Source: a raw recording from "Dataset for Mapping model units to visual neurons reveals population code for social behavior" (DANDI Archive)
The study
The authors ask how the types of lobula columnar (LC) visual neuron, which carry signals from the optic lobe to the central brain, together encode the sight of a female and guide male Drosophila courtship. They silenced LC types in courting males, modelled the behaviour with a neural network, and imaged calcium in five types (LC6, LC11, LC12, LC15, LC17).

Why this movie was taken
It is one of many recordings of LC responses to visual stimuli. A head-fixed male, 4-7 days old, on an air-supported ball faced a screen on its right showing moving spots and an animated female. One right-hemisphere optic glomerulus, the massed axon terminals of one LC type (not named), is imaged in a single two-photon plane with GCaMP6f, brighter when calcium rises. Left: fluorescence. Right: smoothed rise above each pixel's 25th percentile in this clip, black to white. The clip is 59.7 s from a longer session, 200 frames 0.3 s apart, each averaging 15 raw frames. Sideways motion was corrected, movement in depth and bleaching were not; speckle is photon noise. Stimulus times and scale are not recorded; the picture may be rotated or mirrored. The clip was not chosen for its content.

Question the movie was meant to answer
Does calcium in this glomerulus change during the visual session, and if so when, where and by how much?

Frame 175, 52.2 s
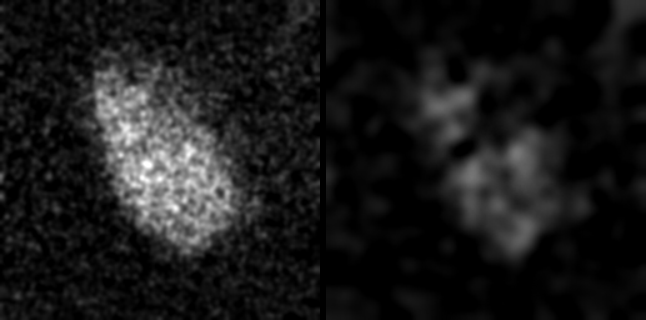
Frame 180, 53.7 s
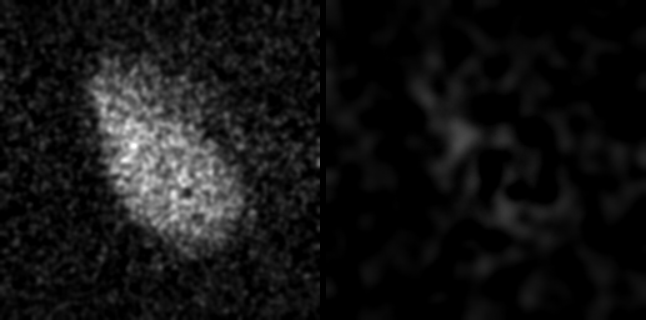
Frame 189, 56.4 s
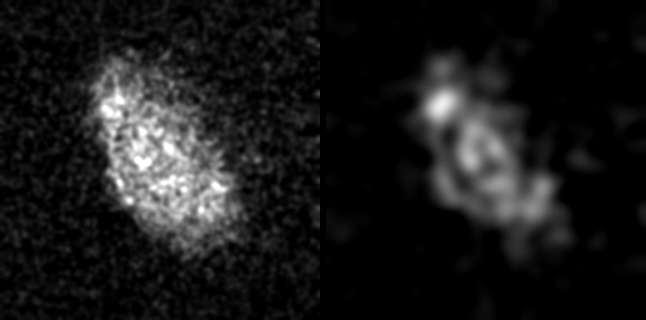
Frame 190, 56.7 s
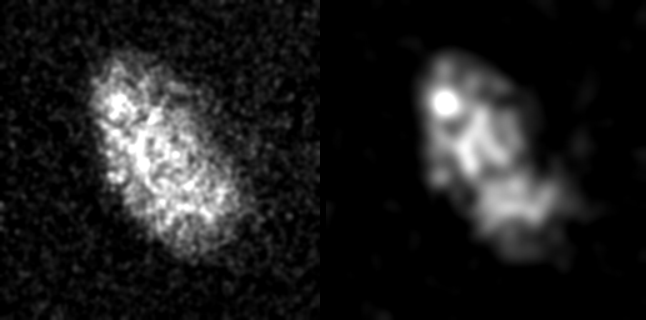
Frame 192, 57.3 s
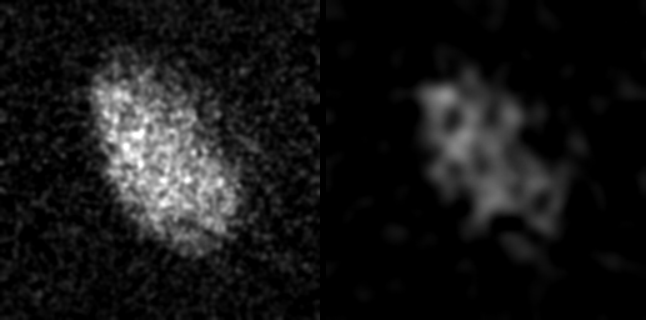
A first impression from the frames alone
The site that leads the weak response lies in or beside a gap in the strong response pattern. Seen: the patch that starts the second response at 51.0-51.6 s falls, as nearly as the close-ups allow, at the dark gap beside the middle band at 45.6 and 57.9 s. Later parts of the weak response do overlap strong sites, so the two patterns are only partly complementary. Inference: the glomerulus may hold interleaved terminal groups from LC neurons viewing different places, one driven early in the second response and another in the strong ones. If cells silent during strong drive were actively suppressed, that would be more novel than different stimulus positions. A pure amplitude change of one shared pattern would not give this layout, but a small depth shift could.

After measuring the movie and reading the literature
Weak response starts where strong responses leave gap
In one recording of a fruit fly's visual nerve endings, a small spot lit up alone for about a second at the start of the one weak response, yet barely brightened in three much stronger responses that lit its surroundings, as would be expected if cells of the same type see different things, which this clip cannot test.

What cannot be tested comes first: the clip has no stimulus times, cell type, second plane or session repeats, so it shows a pattern of activity and not its cause. All counts are one weak response and three strong peaks in one fly.

An optic glomerulus gathers the axon terminals of a whole LC type, and the source study treats it as one summed signal. Here a strong response at 45.6 s is followed by a weak one at about 51-53 s and strong peaks at 56.7 and 57.9 s. The first reader proposed that the weak response begins at a site the strong ones leave dark.

For that site the pixels agree. A compact spot on the left flank rises from 50.7 s to 0.65 dF/F while the glomerulus stays within 0.04. Drawing the spot on two frames and measuring a third still gives about 0.6, so it is not a selected noise peak. In 3 of 3 strong peaks the spot rises little, 0.12 on average, while its ring reaches about 0.4-0.6 and the main band about 1.0. Only 2.7% of edge-matched placements rise as little, although larger outlines make the gap shallower, up to 0.31.

The wider claim does worse. The strong peaks leave two main gaps, and only one lights in the lead. Without the spot, the lead map is essentially unrelated to the strong map; the later weak phase is noisy and its anticorrelation, about -0.2, is near the quiet-frame limit. One site is established; two complementary terminal groups are not. None of five other movies repeats the arrangement, though their LC types are unknown.

Movement in depth remains the main technical rival. The glomerulus is slightly dim and its fine structure matches less well just before the lead. Against this, the match is normal when the spot is brightest, and in quiet frames the spot does not brighten when the match is poor. Averaging 15 raw frames and rigid shifting could not create one lasting interior spot. Suppression is not needed: the spot does not fall below baseline on average in any strong peak.

The simplest explanation, inferred at about 80%, is that boutons of one or a few LC cells dominate the spot and prefer something other than what drives the strong peaks. The nearest paper opened, Morimoto et al., found bouton-sized sites in the LC6 glomerulus with focal receptive fields; single LC arbors mostly intermingle. What is left as new is this single instance, so the interest is low. Repeats in the full session would show whether the spot has a fixed preference.

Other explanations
1. Movement in depth bringing a bright structure into the plane: about 10%. For: depth was not corrected; the glomerulus is about 5-8% dim and its anatomy correlation low just before the lead (frames 167-169). Against: anatomy is back to normal while the patch is brightest; in quiet frames the patch does not follow anatomy (r=-0.13), rises only 0.014 in the worst-matching 10% and never exceeds 0.19; the ring stays within 0.06. No second plane or structural channel can settle it.
2. Active suppression of the patch cells during strong drive: about 4%. For: it rises least among its neighbours. Against: no drop below baseline, mean +0.12 and 0.03-0.31 under all outlines tried. Blur from neighbours could hide a small drop.
3. Spontaneous or non-visual event in one terminal or another labelled cell: about 5%. For: one event, stimulus times unknown. Against: it runs into a wider response of the glomerulus.
4. Photon noise, display or frame averaging: under 1%. Held-out frame 172 still reaches 0.59-0.66, and the spot is in the fluorescence panel.

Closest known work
PMC7744102 (Morimoto 2020; opened, passages): nearest. Putative LC6 boutons imaged in the glomerulus; about 30% have focal spatial maps, receptive field no wider than about 20 degrees; EM shows modest retinotopy. Same: bouton-sized sites in one glomerulus respond selectively. Differs: stimulus positions known, flashing squares. Left as new: only this one instance, a site leading a weak response and lying in a gap of three strong ones.
PMC5293491 (Wu 2016; opened, passages): single LC arbors mostly intermingle across the glomerulus; LC9 and LC10 keep some order. Anatomy, not this activity.
PMC9849133 (Dombrovski 2023; opened, passages): rough axon topography in LC4, LC9, LC22, LPLC1, LPLC4; LC12 and LC17 lack clear separation by output connectivity. Anatomy and wiring, not bouton dynamics.
PMC8270923 (Xenopus olfactory glomeruli; abstract only, not opened): differing axon activity in one glomerulus, another system.

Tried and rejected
Single shared pattern with changing amplitude (rejected at this site). Selection of a noise peak (rejected by held-out frames). Sideways drift (at most 0.8 px). Edge position as the cause (edge-matched placements 2.7%). Clipping as the cause (it understates the effect).
Came out against the wider claim: whole-pattern complementarity is not established; the second gap stays dark in the lead; no focal-in-gap case in 5 other movies; low anatomy match just before the lead.
Raw processing: each frame averages 15 raw frames (0.3 s), which blurs time but cannot make a fixed spot last several frames; rigid shifting and edge mirroring act on the frame as a whole or at its border, not on one interior spot. The single plane and the 60 s excerpt limit the count to one lead event.
A check failed on a grid-indexing error and was rerun as a check. No full-session factorisation or receptive-field mapping was possible.

